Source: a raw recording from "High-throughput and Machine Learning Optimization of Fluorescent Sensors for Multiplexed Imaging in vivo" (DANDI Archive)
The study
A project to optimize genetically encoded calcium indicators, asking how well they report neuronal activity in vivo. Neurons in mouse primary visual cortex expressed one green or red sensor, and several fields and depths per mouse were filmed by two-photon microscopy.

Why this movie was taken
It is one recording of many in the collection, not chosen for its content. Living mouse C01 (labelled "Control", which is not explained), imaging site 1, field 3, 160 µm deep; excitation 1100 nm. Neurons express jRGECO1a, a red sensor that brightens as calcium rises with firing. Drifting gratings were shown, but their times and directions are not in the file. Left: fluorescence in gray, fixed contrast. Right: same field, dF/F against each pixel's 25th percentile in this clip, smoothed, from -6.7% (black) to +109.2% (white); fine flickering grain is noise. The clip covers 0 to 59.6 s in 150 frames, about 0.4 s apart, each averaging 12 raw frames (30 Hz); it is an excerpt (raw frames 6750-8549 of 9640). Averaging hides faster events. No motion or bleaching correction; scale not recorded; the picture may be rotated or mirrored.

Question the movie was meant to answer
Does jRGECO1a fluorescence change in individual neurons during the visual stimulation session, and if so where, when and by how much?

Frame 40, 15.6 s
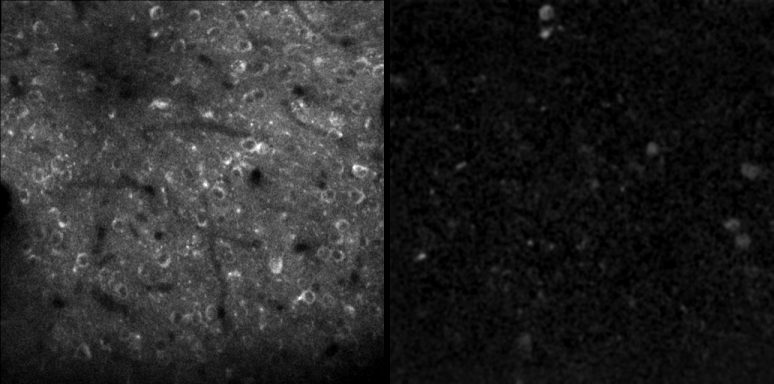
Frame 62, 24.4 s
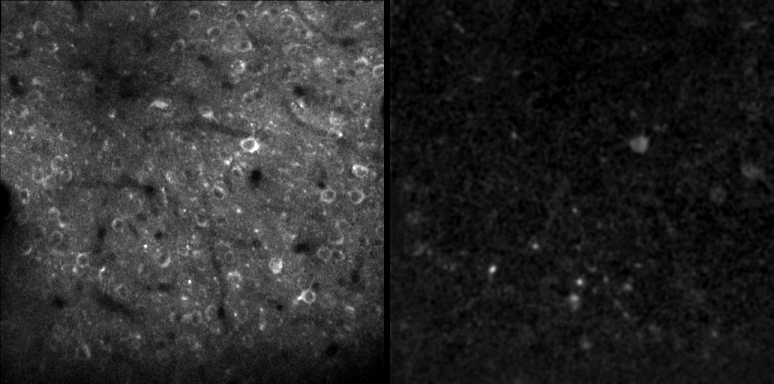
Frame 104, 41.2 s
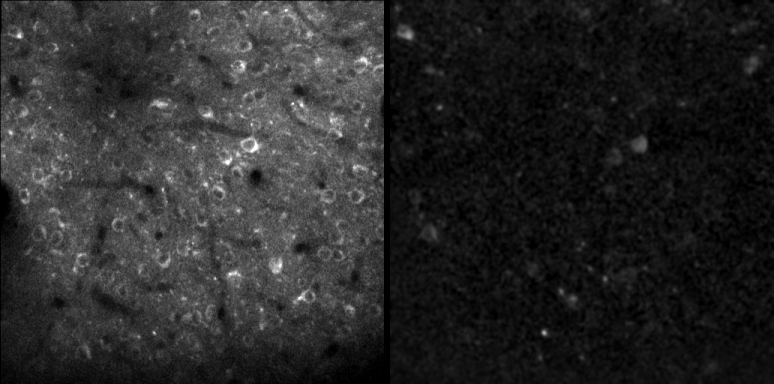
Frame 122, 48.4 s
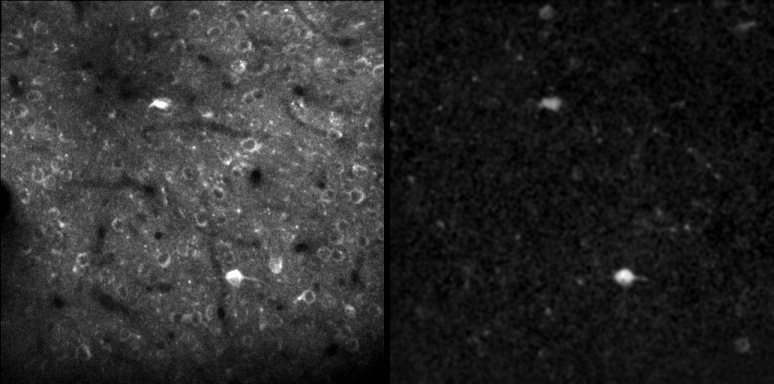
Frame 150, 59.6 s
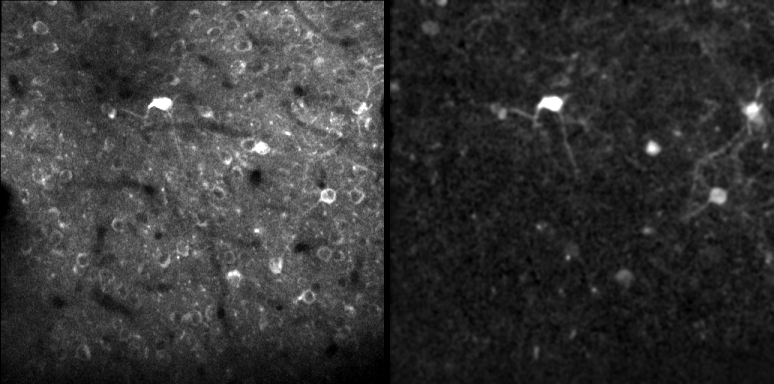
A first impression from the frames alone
Small processes and puncta light up in the low neuron's dendritic territory shortly before its whole-cell bursts. Seen: at 45.6 s a scatter of small spots appears below and beside this soma, just before its rise at 46.4 s. At 54.4 s a diffuse bushy patch, a thin curved line and a streak lie around a still dim soma, just before its rise at 55.6 s and full-arbor filling at 56.0 s. The patch lies near where the ascending dendrite appears at 56.0 s. Known: clustered synaptic input can evoke local dendritic calcium events that help trigger bursts. Inference: these could be dendritic input or dendritic spikes preceding somatic output. They could equally be passing axons or another neuron's arbor. A beaded row in nearby tissue at 25.2 s was not followed by a visible burst, which weakens the link.

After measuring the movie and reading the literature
Bright specks before bursts miss the neuron's branches
Small specks and a hazy glow do appear near a visual-cortex neuron about a second before two of its bursts, but none of the 15 specks seen before the first burst lies on its visible branches, and the branches brighten together with the cell body rather than before it.

The test that the claim most needs, onset order at 30 Hz branch by branch, cannot be run: only 0.4 s averages were supplied. The overlap test that could be run came out against it. The brightenings are real; their assignment to this neuron's dendrites is not supported.

The neuron fills its arbor at frames 118-119 and 141-143, which gives a map of its in-plane branches. At 45.6 s, 0 of 15 puncta lie on that map; chance would put one or two there. During the burst 44 of 64 do, so the test detects dendritic signal. Loosening the match to 6 pixels does not change this. Branch contrast is flat through frame 116 and rises with the soma at 117.

At 54.4 s a broad glow covers the lower middle and right of the field, other cells are active, and the streak looks like another cell. The branch map is bright, but so is the tissue beside it (z 1.0 after subtraction). The patch does not resemble the ascending tuft (r -0.03).

Across four neurons in two movies, 25 of 26 somatic upstrokes had no raised dendritic signal in the preceding frame (z at or below 1.4); the exception follows earlier activity at the clip start. This counts only whole-mask signal, so one small branch could be missed.

Evidence against my reading: frame 115's puncta count is unusually high (rank 0.97); two lower branches reach z 2.5-2.7 at frame 137; extended-mask puncta are marginally frequent at frames 136-138 (p=0.068) and 89-93 (p=0.03, uncorrected); one spot sits near a faint loop. Small soma rises at frames 115 and 136 suggest the area was already becoming active, which fits shared drive but does not prove it.

The ordinary reading is boutons, neighbouring processes and shared local activity in densely labelled tissue. Identity and cause are untested. The nearest opened paper, on V1 layer 5 neurons, reports strong soma-dendrite coupling and warns that overlapping dendrites mimic local events. The record does not discuss this. Nothing is left as new.

Processing: averaging 12 frames merges fast sequences and could make successive events look simultaneous or hide a lead under 0.4 s. A single plane overlays structures within its optical depth and hides out-of-plane branches. The excerpt holds two strong bursts and one weak one, and per-pixel dF/F inflates dim pixels. These limits could produce an apparent association, or hide a true one, so about 5% remains for a genuine link.

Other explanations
1. Local dendritic events in this neuron before output. For: timing, A near a faint loop, two lower branches at z 2.5-2.7 at 137, the marginal excesses above. Against: 0 of 15 at frame 115; no lead in branch contrast; 0 of 6 upstrokes of this neuron had dendrite z above 0.6 in the frame before. About 5%.
2. Axons that drive this neuron. For: active spots in its surroundings, raised count at 115. Against: different spots precede different bursts (E before 94 and 117, not 140; A and C before 117 and 140, not 94). Connectivity cannot be tested here. About 8%.
3. Network or stimulus co-activation of the area: part of the best explanation. Other cells are active at 136-140 and small soma rises coincide with 115 and 136. Grating times are missing, so it is untested.
4. Noise, motion or lysosomal puncta: over 6 sigma and several last more than one frame; drift below 0.1 px; lysosomal aggregates are bright at baseline with lower dF/F (PMC4846379). Below 3%, overlapping with the above.

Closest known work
Nearest: PMC6974354 (opened at passages), mouse V1 layer 5: high soma-dendrite coupling, and overlapping dendrites from other neurons and movement can yield false local signals. Same: coupling and the artefact concern. Differs: layer 5, GCaMP6, identified compartments.
PMC6664352 (opened at passages), review: boutons report presynaptic activity; bAPs are an important source of dendritic calcium. Differs: no such test.
PMC4697630 (opened), layer 2/3 model: clustered input triggers local dendritic spikes, only some effective in evoking output. Same: proposed mechanism. Differs: model.
PMC4846379 (opened at passages), jRGECO1a paper: lysosomal puncta with high baseline and lower dF/F. Differs: static aggregates.
Smith et al. 2013 (PMC6319606) not opened; known only through citations.
Nothing is left as new.

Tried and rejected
Not runnable: 30 Hz per-branch onset order (only 0.4 s averages supplied), alignment to grating times, out-of-plane tracing. First drift routines gave zeros or included the frame in its own reference; repeated with an independent block and control. Mask brightness at 137 seemed to favour the claim until flank subtraction. Similarity of frame 115 to the 118-119 arbor (0.18; 0.14 without puncta; 0.08 with the second template) lies within the range of frames 1-92, though above their 95th percentile of 0.07-0.08 for the first template. Single-axon identity of the row not established. Automatic onset for the top neuron was late in a check, so its puncta count is discarded; a check replaces it. My first report said twenty frames matched frame 115's count; that included 94, 115, 137 and 138 and used a smaller radius, now stated.

